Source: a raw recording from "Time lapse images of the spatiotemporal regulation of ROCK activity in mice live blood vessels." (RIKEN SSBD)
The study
The authors image subcutaneous arterioles of living mice by two-photon microscopy before and after focal laser ablation, used as a model of vasospasm. Different mice express FRET sensors for ROCK, ERK or PKA, or a calcium sensor in smooth muscle.

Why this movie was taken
It is one of several PKA-sensor recordings with ablation and no listed drug. Top: grey, total sensor fluorescence (structure, not activity); blue, second-harmonic signal of collagen or striated muscle (inferred). Bottom: FRET/CFP ratio relative to baseline, blue 0.8, green 1.05, red 1.3 (higher = more PKA activity); dim where signal is weak, grey where a detector saturated. One optical plane, 145 x 36 µm, 0.284 µm/pixel; 38 frames, 5.01 s apart, 0 to 186 s. Frames 1-10 are baseline; 11-13 are black, with no images. Ablation is inferred to fall in this pause; imaging resumes at frame 14 (66 s). Motion and focus are uncorrected. The sensor is not specific to smooth muscle, and the ratio is uncalibrated, can drift or shift with focus, and is unreliable in burned tissue and flowing blood. Oblique streaks in the lumen are probably moving blood cells.

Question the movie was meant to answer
Does the PKA sensor ratio or the vessel's shape change after focal ablation, and if so when and where?

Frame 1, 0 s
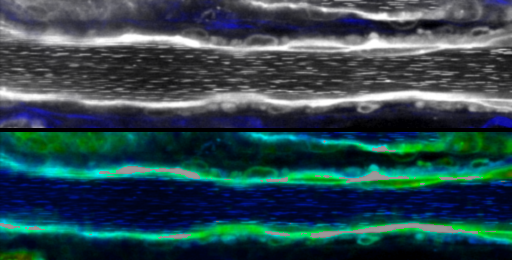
This is a small subcutaneous arteriole, seen in lengthwise section and carrying blood. Endothelial cells line its lumen, and smooth muscle cells wrap around them, setting the diameter and so the flow. Because the sensor is not cell-type specific, the bright, thin inner band is probably endothelium with adjoining muscle, while the rounded bumps along its outer side are probably smooth muscle cells cut across, perhaps with other perivascular cells. Collagen-rich tissue lies outside, and part of a second perfused vessel runs alongside.

Vessel tone reflects a balance. Calcium and ROCK favour myosin phosphorylation and contraction; in smooth muscle generally, cAMP activates PKA, which opposes both and promotes relaxation (in coronary muscle by inhibiting RhoA and so freeing myosin phosphatase, PMC5344336). Focal ablation will injure the wall, and the test is whether PKA activity shifts as the vessel responds, and whether it does so locally or along the wall.

At this point the arteriole is uninjured and open, with a lumen of about 13 µm on average, wider in one half than the other (roughly 10 to 16 µm) and with no focal narrowing. Streaks throughout the lumen indicate brisk flow. The readable wall sits near or slightly below its reference ratio, in patches that need not mean real differences in PKA activity. The brightest wall segments are saturated and cannot report PKA, and the low luminal ratio reflects flowing blood.

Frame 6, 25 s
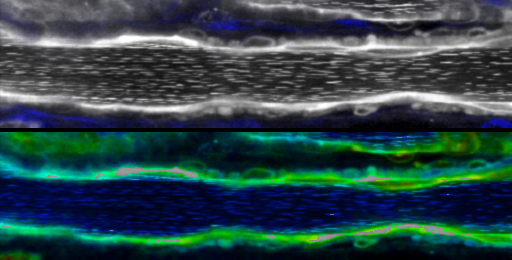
The uninjured arteriole stays open and perfused, with no focal narrowing and blood cells still streaking through it. Its walls drift slightly apart, by about half a micrometre to a micrometre (roughly 3 to 5%) along much of its length. That could be a slight loss of tone, or the optical plane creeping toward the vessel's midline; nothing suggests contraction.

The PKA ratio is less steady. It creeps upward from frame to frame, from just below reference to about reference or modestly above it, along one half of the arteriole on both walls, and the neighbouring vessel's wall rises too, most clearly by 25 s. The other half stays mostly below reference. A small rise in cAMP and PKA activity shared by both vessels is possible, for instance from a circulating or nerve-derived signal, and the slight widening would fit it. A slow focus shift or unequal bleaching of the two fluorophores seems at least as likely, since sensor brightness also changes, some saturated segments become readable, and the same focus shift could widen the section. Any rise after ablation must therefore be judged against this pre-injury upward drift.

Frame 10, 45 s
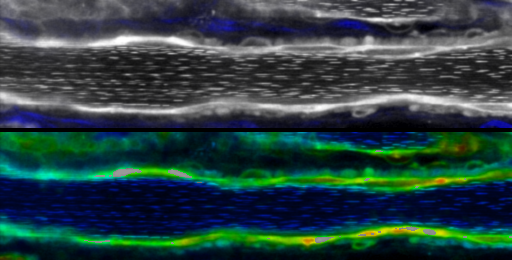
The arteriole is still uninjured and open in this last image before the pause. Blood cells still stream through, and over the 45 s of baseline its walls have moved apart by about a micrometre (around 5%) along most of its length, a slight relaxation or a slow shift of the focal plane. No part constricts.

The PKA ratio keeps creeping upward, now clearly above reference in patches of the thin inner band on both walls and beside the neighbouring vessel. The half that had lagged has partly reached reference, with only its far end still below. The rounded outer cells, probably smooth muscle, stay near or slightly below reference, although some of them have also edged up. If the rise is real, it is therefore strongest in the endothelial layer.

However, the highest values lie in the brightest wall, often beside saturated patches that shrink as the signal dims, so near-saturation, bleaching or focus could produce them. Focus does wander: one wall's inward bulge flattens at 40 s and returns by 45 s. The pre-injury ratio has thus not reached a plateau.

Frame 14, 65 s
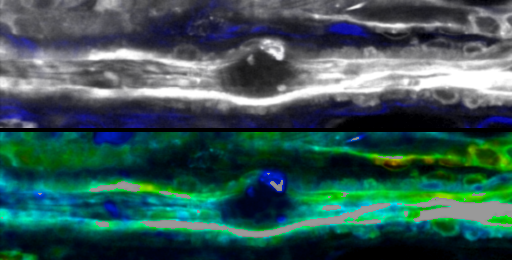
The arteriole has gone into spasm. During the unimaged pause its muscle contracted on both sides of a new injury, and the walls moved inward until the lumen, once about 13 µm wide, is nearly closed. The inner lining has probably buckled into lengthwise folds, seen as fine strands filling the former lumen; this crowding would brighten and saturate the wall. Blood streaks have vanished, so flow has probably stopped or nearly so. The neighbouring vessel remains open but has lost its streaks too, apart from one smeared body that must be moving slowly, perhaps because its flow was affected as well.

At the injury, marked by bright debris on one wall, a dark pocket about as wide as the old lumen stays open. Muscle there is probably damaged and unable to contract, while calcium entry and ROCK may drive contraction beyond it.

Readable PKA ratio has fallen along much of the constricted wall, more clearly on one side of the pocket, reversing the earlier upward drift; the neighbour's wall stays elevated. Reduced PKA activity would favour contraction, but movement, focus and saturation leave this uncertain. The low ratio in the debris is not interpretable.

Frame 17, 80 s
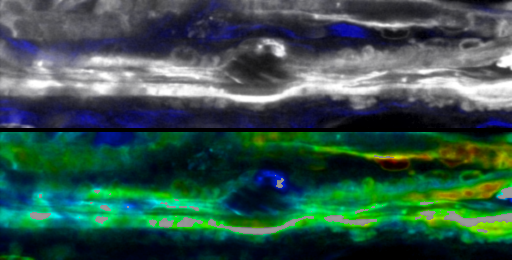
The spasm is still tightening in the arm farther from the neighbouring vessel, whose walls have drawn in by a further 2 µm or so since 65 s and now span little over half their resting outer width; smooth muscle there goes on shortening after the first closure. The pocket becomes shallower, as its uninjured wall bows less.

Blood nevertheless begins to move. At 65 to 75 s the pocket held compact bright bodies, probably blood cells or platelet clumps, that shifted little during each scan; at 80 s long, steeply slanted streaks cross it, which means cells moving far more slowly than in the flat, short dashes of the baseline. The far end of the arm beside the neighbouring vessel opens a gap of about 4 µm at the same time, so pressure may be starting to reopen it there, although a focus change could contribute.

The PKA ratio rises frame by frame: the low values beside the pocket recover to about their pre-injury level, and wall near the reopening end climbs well above it. The opposite end stays low. Higher PKA activity would favour relaxation, perhaps through prostacyclin or another cAMP-raising signal. Yet the neighbour's wall rises just as strongly without visibly changing diameter, so a shared signal, continuing drift or focus remains possible. The earlier fall was therefore brief at most.

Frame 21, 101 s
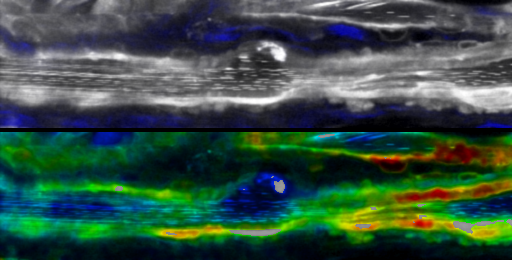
The spasm is releasing, unevenly, and brisk flow is returning. Bright clumps, probably platelet or cell aggregates freed from the injury or the stagnant lumen, travel with the first flow: at 85 s one blocks the mouth of the narrow segment and another sits in its reopening far end, by 90 s the first has gone and another lies at the opposite mouth of the pocket, and at 96 s several are scattered through the vessel. By 101 s they have largely cleared.

The arm farther from the neighbour widens most: its walls move outward, its folded lining spreads, and by 101 s blood cells fill a lumen roughly 60% of its resting width. Streaks flatten into short dashes between 85 and 101 s, so cells are speeding up. The wall opposite the injury bulges less because its neighbours have relaxed outward to meet it. The other arm stays narrow next to the pocket, while its far end carries flow through a lumen about half its resting width. Streaks reappear in the neighbouring vessel at 90 s, supporting linked flow; the slow ones slant the opposite way to those in the arteriole, so its blood runs in the opposite direction, as in a paired vein.

Readable PKA ratio climbs along both arms, to about 1.15 to 1.25 in their inner bands near the injury and toward the neighbour. That fits cAMP-driven relaxation, but returning pressure could also force the vessel open. The ratio is as high in the still-narrow segment and the neighbour as in opened wall, so it does not map onto dilation, and drift or focus remains possible.

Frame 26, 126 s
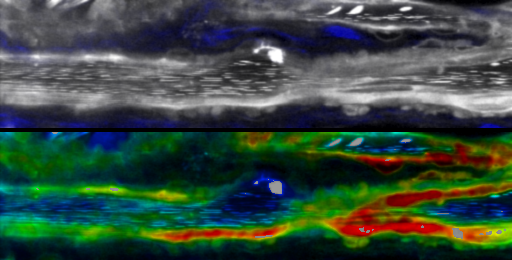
The arteriole is still recovering, faster in one arm than the other. In the reopened arm the walls hold or part slightly and the folded lining smooths out, so by 126 s blood cells stream through a fairly even lumen and the wall opposite the injury barely bulges. The other arm stays narrow near the injury, with folds and a thin slit near its axis, but its far end goes on widening slowly, to nearly 8 µm. The bright material at the injury has become a compact cap roughly twice its size at 75 s, although overall sensor signal has dimmed. It is therefore probably a small platelet thrombus building on the injured wall rather than inert debris; it hardly obstructs flow. Platelets in such sensor mice do show up in thrombi (PMC7383902).

The PKA ratio rises steadily rather than in a burst, most strongly in the inner band of the constricted segment and along the wall opposite the injury, where parts now reach the top of the displayed range. That high wall includes the part of the opened arm nearest the injury, while the same arm's far end stays near reference. Ratio thus follows position along the vessel better than dilation: the signal may be largely endothelial, or PKA may act too slowly to overcome contraction there. The neighbour's wall is also high, so a shared signal or drift remains possible.

Flow in the neighbour fluctuates: streaks are absent at 111 s and return by 116 s, and large bright bodies, perhaps leukocytes or aggregates, are present at 126 s.

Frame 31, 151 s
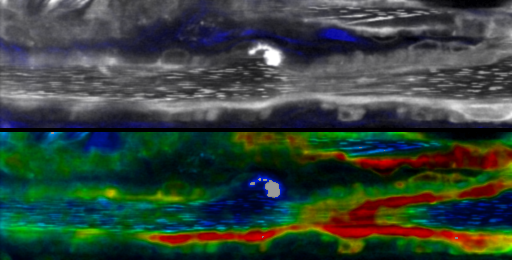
The spasm keeps releasing, now mainly in the arm that had lagged. Its far end, already partly open, widens faster: from 126 to 151 s its lumen grows from nearly 8 to about 11 µm, some four-fifths of its resting width, and streaming blood fills more of the gap between the folds, reaching back toward the injury. By 151 s the tightest narrowing is a short stretch beside the injury, probably where the contractile stimulus remains strongest. The opened arm changes little. The bright cap on the injured wall, probably platelets, grows by about 40% while blood streams past it. The neighbour's large bodies are gone by 131 s, so they were not stuck there, but its flow is not uniform: long slanted streaks at 151 s show some cells moving slowly beside faster ones.

The PKA ratio keeps rising opposite the injury and in the lagging segment, where more and more of the inner band sits at the top of the displayed range, so a plateau there would be hidden from a continued rise. A high-ratio segment is now opening, as slow PKA-aided relaxation would predict. Returning pressure could do the same, and the other arm opened with a high ratio only near the injury. Rounded, muscle-like cells are mostly just above reference beside the high inner band, lower than it but themselves higher than at 65 s, so the signal is strongest in the probable endothelium without being confined to it. Wall brightness continues to fall, so bleaching or drift remains possible.

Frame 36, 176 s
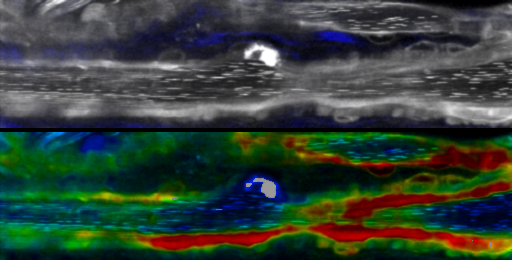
The spasm keeps releasing, slowly, in the last narrow stretch beside the injury. The folded walls there draw apart: the two high-ratio inner bands, which met across the axis at 151 s, are separated by 176 s, and blood-cell streaks reach closer to the injury. A short constriction persists next to it. The opened arm has nearly reached a steady width, about 70% of its resting outer width, and both vessels carry flow throughout. The probable platelet cap on the injured wall grows a little more but leaves most of the lumen free.

The PKA ratio stays high opposite the injury, in the relaxing segment and beside the neighbour, and the stretch of wall at the top of the displayed range keeps expanding, most clearly opposite the injury. Whether activity there has levelled off cannot be read, because the scale ends at that value. Continued relaxation is consistent with high PKA activity slowly offsetting contraction, or with pressure and fading calcium or ROCK drive doing the work.

At 156 s two rounded bodies, possibly leukocytes, lie along the opened arm's lining; by 161 s they are gone, so neither stuck firmly. The neighbour looks wider from 161 s, but nearby tissue changes simultaneously, so a focus shift is likelier than dilation.

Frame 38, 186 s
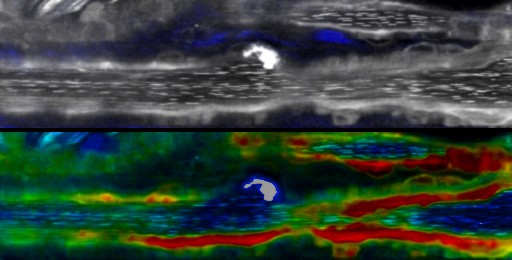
The arteriole ends the recording still recovering from spasm. Beside the injury, a little more blood now passes through the last narrow stretch: streaks run from the pocket between the folded walls to the reopened far end, where the lumen also looks wider at 186 s. Nearby tissue and the neighbouring vessel change shape in that same frame, so a focus or motion shift may account for part of this. The constriction next to the injury has not fully released. The bright cap on the injured wall has grown to about three times its size at 75 s, probably a small platelet thrombus, yet it does not cross the lumen and blood streams past it.

The PKA ratio stays high, at the top of the displayed range in the inner bands opposite the injury and in the last segment to reopen, and still high beside the neighbour; any further change there would not show. The vessel's response is therefore clear: rapid closure, then uneven reopening over about two minutes. The PKA response is not. Sustained PKA activity could aid relaxation, but the ratio was rising before injury, is shared by the neighbour and does not track dilation, so cause cannot be assigned.

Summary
An arteriole sets blood flow through the balance of smooth muscle contraction, driven by calcium and ROCK, and relaxation, which PKA generally promotes in muscle. From 0 to 45 s this vessel stayed open, with a lumen of about 13 µm and brisk flow; its walls drifted apart by about 5% and its PKA ratio crept upward. By 66 s, after the unimaged pause, the walls had closed in on both sides of an injury, the lining had probably buckled into folds, and streaming blood had vanished. A pocket stayed open at the injury, probably because muscle there could not contract.

The spasm was tightest at about 80 s, when slow flow reappeared. Bright clumps then moved through as flow sped up. One arm reopened by 101 s and later steadied at about 70% of its resting outer width. The other arm lagged: its far end opened from 80 s, to about half its resting lumen at 101 s and four-fifths at 151 s, but it remained constricted beside the injury. A bright cap on the injured wall, probably a small platelet thrombus, tripled in size from 75 to 186 s without blocking the lumen. The ratio fell along parts of the constricted wall at 66 s, recovered by 80 s, then rose until much of the inner band reached the top of the display.

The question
The movie answers this partly. The shape change is clear: the open vessel at 45 s is nearly closed at 66 s, tightest at 80 s in one arm, which has reopened at 101 s; the other reopens from its far end between 80 and 186 s. Onset and the first response are lost in the pause.

The ratio also changes, with a brief, uncertain fall at 66 s and then a sustained rise, highest opposite the injury, in the lagging arm and beside the neighbouring vessel. Whether it levelled off is hidden by the display limit. Whether ablation raised PKA activity is unresolved. The ratio was already climbing at 0 to 45 s, and by 126 s much of the high wall is near, on either side of, where that trend alone would have taken it. The neighbour shares the rise, and bleaching, focus and saturation can shift it. Among three sister recordings, the overall ratio climbed far after ablation only in the one where it also climbed before. The arm that opened first had a high ratio only near the injury, so the ratio does not predict dilation.

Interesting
The PKA rise is largest in the lining but not confined to it. A rounded, muscle-like cell beside the lagging arm rises from 66 s onward together with the inner band, though less. No delay from lining to muscle is seen. This could mean a shared cAMP signal such as prostacyclin, or drift across all layers. Confidence is low, because signal could bleed between layers or focus could shift. Cell-specific sensors and cyclooxygenase inhibition would test it.

The two arms recover at different speeds. They may differ in pressure, injury, contractile drive or substances shed from the thrombus downstream. The asymmetry is clear, its cause unknown. Measuring flow direction and ROCK activity in each arm, and moving the ablation site, would separate these. Platelets matter too: prostacyclin and nitric oxide are known to restrain thrombi through PKA (PMC7383902), and the cap here stays small, whereas in two sister recordings it grows to fill much or all of the lumen. A platelet label would test the identity.

Streaks all but disappear from the neighbour with the spasm and return by 90 s, suggesting connected circulation or a shared signal. Slow streaks in the two vessels slant in opposite directions, so their flows oppose, as in an arteriole with its paired vein. Confidence is moderate for the association, low for cause. Tracing the branches with an injected dye and mechanically occluding the arteriole without ablation would distinguish lost flow from injury signalling.

